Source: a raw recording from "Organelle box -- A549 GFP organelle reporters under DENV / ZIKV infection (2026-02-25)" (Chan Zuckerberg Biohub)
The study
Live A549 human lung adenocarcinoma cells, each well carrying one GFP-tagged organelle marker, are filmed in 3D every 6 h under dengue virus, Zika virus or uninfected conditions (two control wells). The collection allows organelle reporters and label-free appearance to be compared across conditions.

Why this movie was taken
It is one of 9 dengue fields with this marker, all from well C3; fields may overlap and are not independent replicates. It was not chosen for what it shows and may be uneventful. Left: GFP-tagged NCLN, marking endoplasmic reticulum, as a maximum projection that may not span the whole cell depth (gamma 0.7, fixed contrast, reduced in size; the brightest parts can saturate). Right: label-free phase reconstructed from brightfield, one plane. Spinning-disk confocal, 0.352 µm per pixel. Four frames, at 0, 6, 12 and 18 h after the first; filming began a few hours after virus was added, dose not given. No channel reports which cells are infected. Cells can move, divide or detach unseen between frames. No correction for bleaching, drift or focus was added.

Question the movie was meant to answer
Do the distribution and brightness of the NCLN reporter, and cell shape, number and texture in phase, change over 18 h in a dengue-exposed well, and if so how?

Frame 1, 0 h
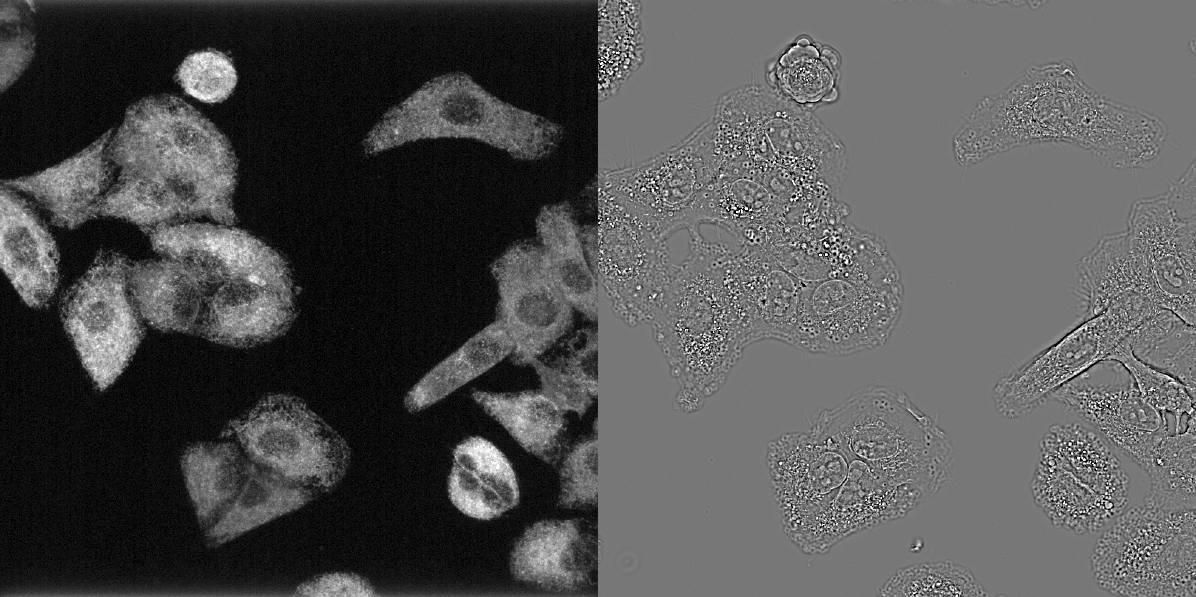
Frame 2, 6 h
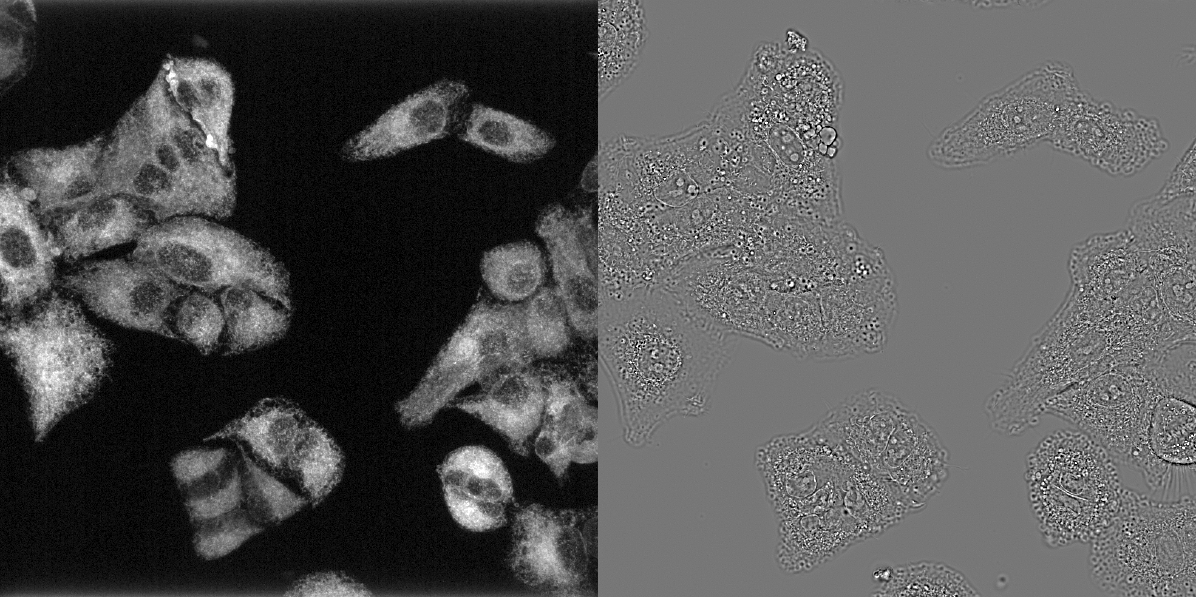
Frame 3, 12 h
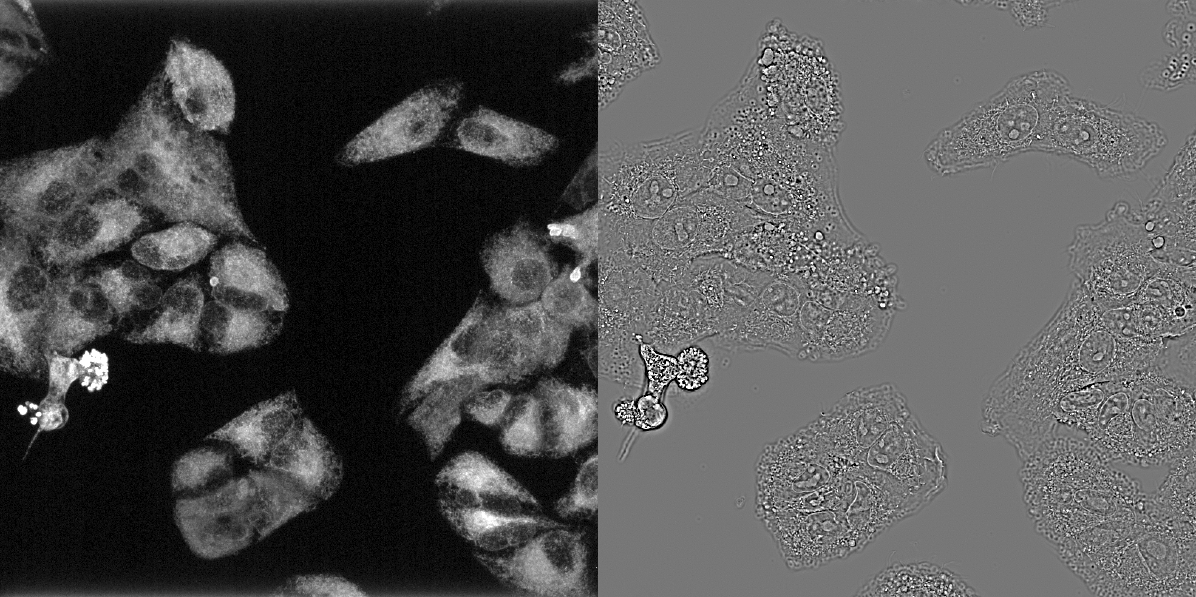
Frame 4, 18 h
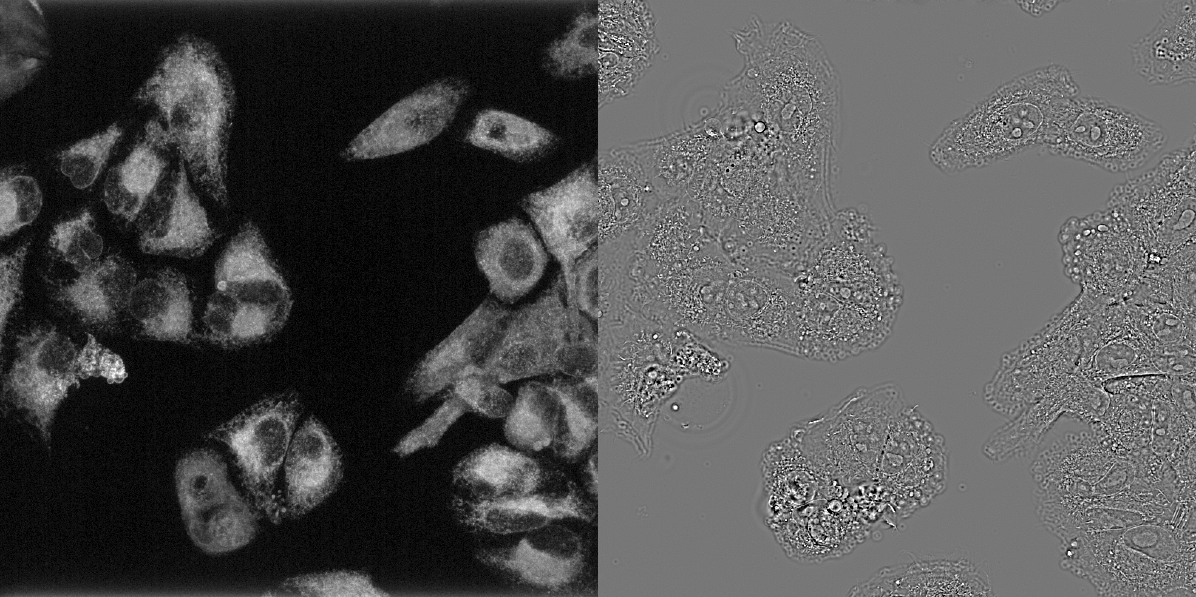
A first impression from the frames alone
ER gathers into one dense mass beside the nucleus while the cell sheet stays joined. Seen: at 6 h NCLN fills most of the island. By 18 h many cells hold it in a single mass on one side of the nucleus, with sparse margins, although phase still shows continuous cytoplasm. Coverage of the island's phase area falls from 73% at 12 h to 53%, and mean signal by about a third. Known: dengue and Zika gather ER membrane near the nucleus. Inference: this could be viral gathering, or loss of the microtubule and contact-site tethers that hold the ER outward. The lower mean signal argues against simple compaction of a constant pool within the imaged depth. It suggests that some ER lies outside the projection or that reporter was lost.

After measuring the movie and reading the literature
Cell's membrane factory retreats beside nucleus in dengue well
In one island of human lung cells in a dengue-exposed well, the marked endoplasmic reticulum became strongly one-sided around the nucleus in 8 of 11 cells by 18 hours, against 0 of 12 positions at 6 hours and 3 of 81 uninfected cells, which resembles known dengue and Zika remodelling, although infection of these cells was not tested.

Three tests that would settle the cause cannot be run here: no viral marker, no full-depth stack, and only one dengue well. The repeat test in DENV_8 was weak. The claim is therefore limited to one island.

In that island the change is clear. The endoplasmic reticulum normally spreads through the cytoplasm. At 6 h the NCLN reporter fills 84 to 89% of the phase-defined area; by 18 h it covers 55 to 66%, and lies to one side of the nucleus. Measured around hand-picked nuclei, 8 of 11 cells were strongly one-sided at 18 h, against 0 of 12 at 6 h and 3 of 81 in three uninfected fields. ER-poor cytoplasm well inside the free edge rose from 8% to 33% between 12 and 18 h, while phase area did not shrink. Some masses were present by 12 h; the top cell has none by eye.

The effect is local. Elsewhere in the same field 2 of 10 cells were one-sided, and in DENV_8 2 of 19, not different from uninfected (p = 0.27). DENV_8 does hold a few striking bright masses. My shuffled-tile score was stronger (6 of 10 dengue, 1 of 22 uninfected) but only partly blind. Zika_1 shows round inclusions instead.

Could the imaging make it? The right island kept its coverage and nearly its signal, drift was at most 2 px and fine contrast held, which excludes bleaching and a field-wide focus shift. A maximum projection of limited depth could still hide thin ER if this island changed height, and it blends overlapping cells. A broad multinucleate sheet at 12 h was replaced by compact cells and debris at 18 h, so part of the change may be cell turnover.

The most likely cause, inferred and not tested, is the known viral gathering of ER. Zika condenses ER into one compartment beside a bean-shaped nucleus and DENV-2 does similarly, though mature at 48 h. Related work shows perinuclear ER concentration in live cells and one-sided clustering in A549 with West Nile and Zika. Tether or microtubule loss was not tested, and the literature disagrees on microtubules.

The summed reporter fell 37% and the masses did not brighten, whereas a live dengue reporter elsewhere saw perinuclear signal rise. This agrees with the first reader that simple compaction of a constant imaged pool does not suffice, but it cannot separate reporter loss from hidden depth or cell turnover. The record reports no results and no paper was found.

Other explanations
Probabilities are for main cause.
1) Cell replacement or loss of an overlying cell (0.15; likely contributor to lost signal): a broad diffuse sheet with several nuclei covers the upper island at 12 h; at 18 h compact cells and rounded debris are there. Against: lower-right cells also lost coverage from 6 to 18 h, and the phase outline is kept. Cells were not tracked, so the same cells before and after are not shown.
2) Local height change or incomplete projection depth (0.12 as main, 0.3 as contributor to the lost sum). Against: right island and fine contrast unchanged, margin reticulum visible at high gain. Not excluded.
3) Local stress, microtubule or ER collapse before death, not replication compartments (0.1): dying cells are present in both dengue fields. Tether or microtubule loss is untested.
4) Ordinary density or division compaction (0.08). For: compact cells in uninfected islands. Against: 3/81 above 0.5 and 0/81 above 0.6, coverage rises as controls crowd.
5) Bleaching: rejected, right island kept its signal.

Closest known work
Nearest: PMC8699624 (passages opened): Zika condenses dispersed ER into one compact compartment beside a bean-shaped nucleus in SNB19 cells; DENV-2 forms similar ones, mature at 48 h. Same: one juxtanuclear ER body. Differs: fixed stains with KDEL and calnexin, slower for dengue, infection marked. What is left as new here: only the NCLN reporter in live A549, and the unexplained fall in signal.
PMC10754076 (passages opened): live ER reporter; flavivirus concentrates about 50% of ER in perinuclear compartments, mostly Zika in HeLa; dengue in a supplementary figure not available to me. Movement independent of microtubules.
PMC13288479 (passages opened): A549, West Nile and Zika replication vesicles with calnexin-marked ER cluster on one side of the nucleus, dependent on HDAC6 and microtubules; no dengue result in the passages read.
PMC9640912 (passages opened): live ER marker in dengue-infected U2OS; perinuclear signal rises over 20 h, opposite to the fall here.
PMC3366941 (passages opened): DENV-2 rearranges and enlarges ER by 12 h in 2fTGH cells.
PMC7708840 (search opening only): dense central tubular ER matrices in Zika infection.

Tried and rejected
Results against a well-wide dengue effect: DENV_8 per-cell asymmetry 2/19, p = 0.27; rest of this field 2/10 (rank p = 0.017, Fisher p = 0.09); peak-to-surround ratio fell in DENV_5 (0.46 to 0.32) but stayed 0.59 to 0.66 in DENV_8 against 0.49 to 0.61 in controls; weak coverage loss in DENV_8. Phase texture did not become more correlated with GFP (0.62 to 0.57 at 12 to 18 h), so gathering of other organelles is not shown. Bleaching, drift, saturation and field-wide focus loss rejected. Cell tracking not possible at 6 h gaps. Zika cells and time courses in controls were not scored per cell.

